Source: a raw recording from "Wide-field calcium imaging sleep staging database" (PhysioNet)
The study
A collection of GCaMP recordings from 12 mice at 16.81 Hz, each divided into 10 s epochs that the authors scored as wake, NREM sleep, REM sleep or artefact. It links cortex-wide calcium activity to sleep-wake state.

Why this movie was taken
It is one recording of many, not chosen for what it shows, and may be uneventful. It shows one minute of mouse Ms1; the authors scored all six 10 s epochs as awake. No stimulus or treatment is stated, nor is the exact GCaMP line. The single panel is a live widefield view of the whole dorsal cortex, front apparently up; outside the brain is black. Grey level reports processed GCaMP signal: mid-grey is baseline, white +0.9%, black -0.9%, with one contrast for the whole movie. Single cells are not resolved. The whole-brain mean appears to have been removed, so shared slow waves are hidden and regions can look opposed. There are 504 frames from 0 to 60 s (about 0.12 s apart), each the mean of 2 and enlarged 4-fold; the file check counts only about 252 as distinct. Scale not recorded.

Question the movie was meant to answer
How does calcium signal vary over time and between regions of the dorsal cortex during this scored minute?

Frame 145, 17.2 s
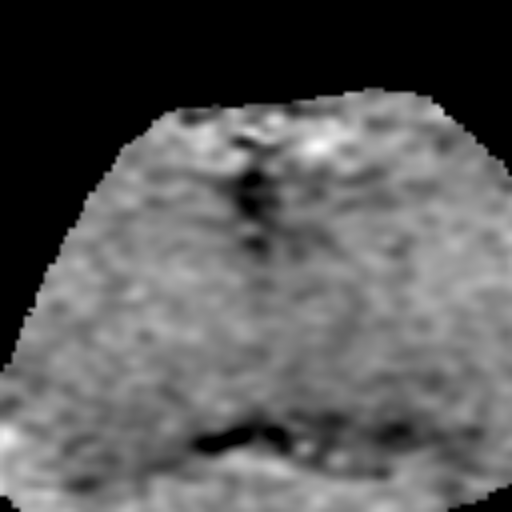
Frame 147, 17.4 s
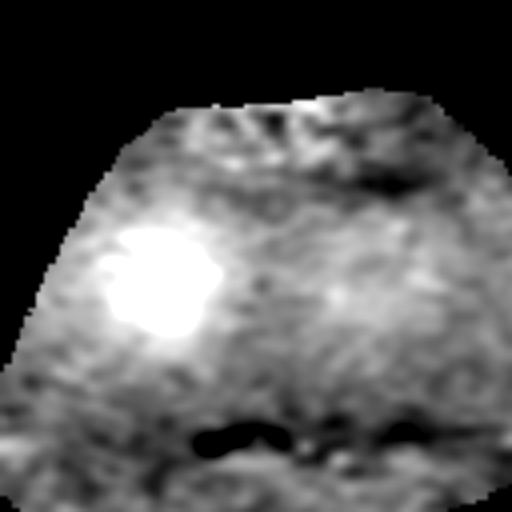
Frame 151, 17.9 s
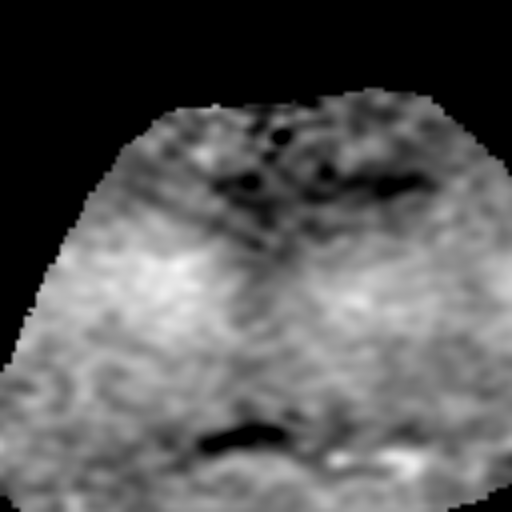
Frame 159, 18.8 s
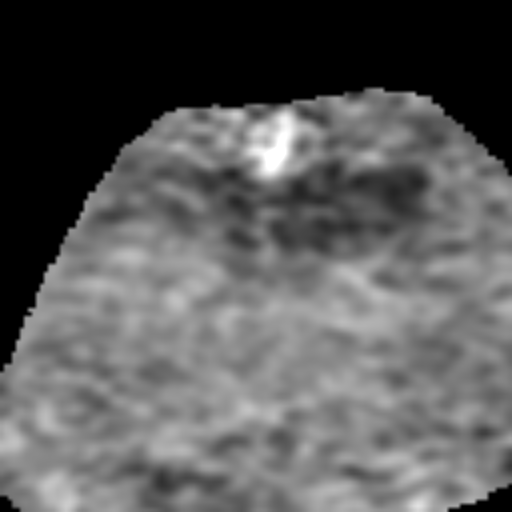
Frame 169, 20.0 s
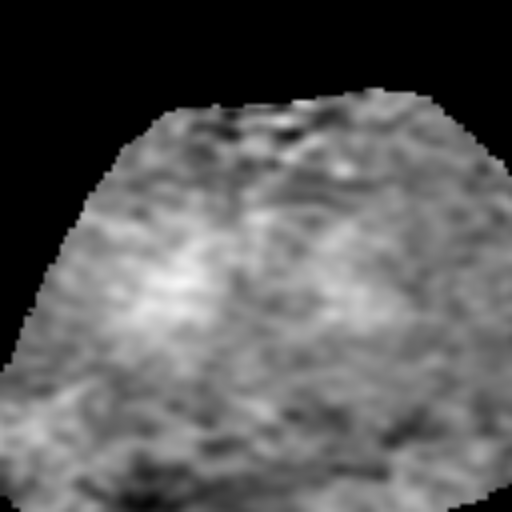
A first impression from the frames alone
Compact left sensorimotor burst with a weaker, slightly later right partner; the same left bias recurs in later events. Seen: at 17.3-17.4 s a compact left patch passes the +0.9% display limit within about a quarter of a second, while the right partner reaches only about 0.5% roughly one step later; both fade in place over more than a second. Left-weighted paired rises also occur near 12.9, 20.0 and 59.8 s. Known: limb sensory input drives opposite sensorimotor cortex, and callosal axons link the two sides. Inferred: repeated right-limb use or feedback recruits left cortex, with callosal or weaker direct input on the right. The repeated asymmetry without any stated stimulus is not explained by the background; uneven imaging could contribute.

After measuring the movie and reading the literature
Uneven left-right limb-cortex burst during probable movement
In one awake mouse, brief bursts in the probable limb-touch areas of both brain halves look larger on the left in all seven bursts found, but fast signals over much of the back of the left half are always bigger in this mouse, even between bursts and in a short sleep spell, so the bias need not mean repeated use of the right limb.

What cannot be tested comes first. There is no limb video, muscle recording, raw brightness or calcium-insensitive channel, so which limb moved, and whether the two sides are imaged equally well, are open.

The burst itself is real. At frames 145-147 a left patch over probable limb-sensory cortex climbs from 0.16% to the +0.9% display limit; its mirror partner reaches 0.50% a frame later, and both fade in place. The left peak is larger in 7 of 7 such bursts, in three of four recordings of this mouse. Noise intervals put the ratio above 1 in only 3 of 7; the other four are too noisy singly.

The right-side delay is not established. On unclipped pixels it is about 40 ms, a third of a frame, and across seven bursts it is positive in five and negative in two. Stimulated rats show about 8 ms, beyond this sampling.

Movement is likely but inferred. Vessel edges jump near 6 of 7 bursts, yet only 6 of 18 jumps have a burst. So motion does not simply paint the patch, and movement does not always bring one.

The test that matters is whether left exceeds right only in bursts. It does not. With bursts removed, fast signal in the limb area is left-larger in 4 of 4 recordings, about 1.4 to 1.7-fold, and 1.5 to 2.1-fold for its coherent part. Barrel, parietal and visual areas share the bias; motor does not. It is the same in the one NREM epoch (1.67) as in wake around it. Repeated right-limb use does not predict this. Uneven expression, window clarity or focus could.

Several measurements oppose a pure gain account. Motor cortex is near 1, and slow signals are balanced or right-larger in some areas. Peak ratios reach 3.4 to 3.8 in two other bursts, though too noisy to separate. Small paired peaks in one recording have a ratio of only 1.2. Slow right-dominant spells occur. Some one-sided drive may remain.

Processing matters. Clipping understates the left peak; two-frame averaging blurs lag; global-mean removal could shift ratios. Six one-minute excerpts, four from this mouse, cannot speak for mice generally; two others showed no such burst.

The nearest opened paper finds limb somatosensory areas most informative about spontaneous locomotion, with a left-larger score put down to individual differences. What remains new is a standing bias in one mouse, probably technical. The source paper was not found.

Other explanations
1) Right-limb movement or touch drives left cortex, with weaker callosal or direct drive on the right (about 25% as main cause of the bias; may contribute in any event). For: stimulated limbs give a larger, earlier opposite-side response; edge jumps accompany 6 of 7 bursts; point ratios in fc4/fc5 exceed the standing ratio; true left peak at 17.4 s is clipped. Against: the bias exists between bursts, in one NREM epoch and in non-limb areas; lag unresolved; no limb record. 2) A stable biological left-right difference in posterior cortex of this mouse (about 7%). For: motor cortex spared, slow signals not left-larger everywhere. Against: cannot be told from expression or window gain. 3) Motion or vessel artefact paints the patch (about 5%). For: 6 of 7 bursts coincide with edge jumps. Against: 12 of 18 jumps have no burst, patches are smooth, mirror-placed and decay over about 1 s. 4) Other or chance: about 3%. Global-mean removal can darken other areas and, if subtracted with pixel-wise weights, could change left-right ratios; a uniform subtraction cancels in the left-minus-right difference but not in the ratio. Clipping understates the left peak; it cannot create the bias.

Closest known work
Nearest: PMC10986998 (opened, passages): cortex-wide calcium imaging in locomoting mice; limb somatosensory areas best separate moving from rest, left score 0.054 vs right 0.024, which the authors ascribe to individual differences. Same: spontaneous movement, same areas, left-larger. Differs: decoder score, not burst amplitude. What is left as new here: only that, in one mouse, a left-larger burst sits on a standing posterior left excess of fast signal. PMC3400596 (opened): rat paw stimulation with voltage dye; forepaw 0.39% at 9.4 ms contralateral, 0.24% at 17.6 ms ipsilateral. Same: larger/earlier with weaker/later partner. Differs: stimulus, anaesthesia, rat, 8 ms lag far below this frame time. PMC6814845 (opened): mouse limb stimulation, primary contralateral then secondary ipsilateral response; evoked, voltage dye. PMC5648115 (opened): GCaMP in awake and anesthetized mice, global signal regressed, no limb-motion recording, homotopic correlation; no single-burst laterality in passages read. PMC10097678 (opened): passive forelimb displacement activates contralateral S1 and M1; only contralateral maps in passages read. PMC7332290 and PMC13609482, opened: movement tracking with mesoscale imaging; no matching laterality in passages read.

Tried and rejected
Frame lag as evidence for callosal delay: 119 ms sampling, clipped left peak, 5 positive and 2 negative of 7. Claim that fc4/fc5 bursts exceed the standing ratio: withdrawn, intervals too wide. Gaussian fits for true left height: parameters hit bounds. Repeated frames: none identical. Shot noise as the standing left excess: fine pixel residuals differ only 5-12%, and coherent half-ROI signal carries the bias. Uniform left-hemisphere gain as a complete account: motor near 1 and slow bands differ. Midline misplacement: +-2 px changes little. Ms8 and Ms3 as strict controls: ROIs not registered. Correlation of edge motion with the left trace over whole movies is weak, 0.08-0.29.

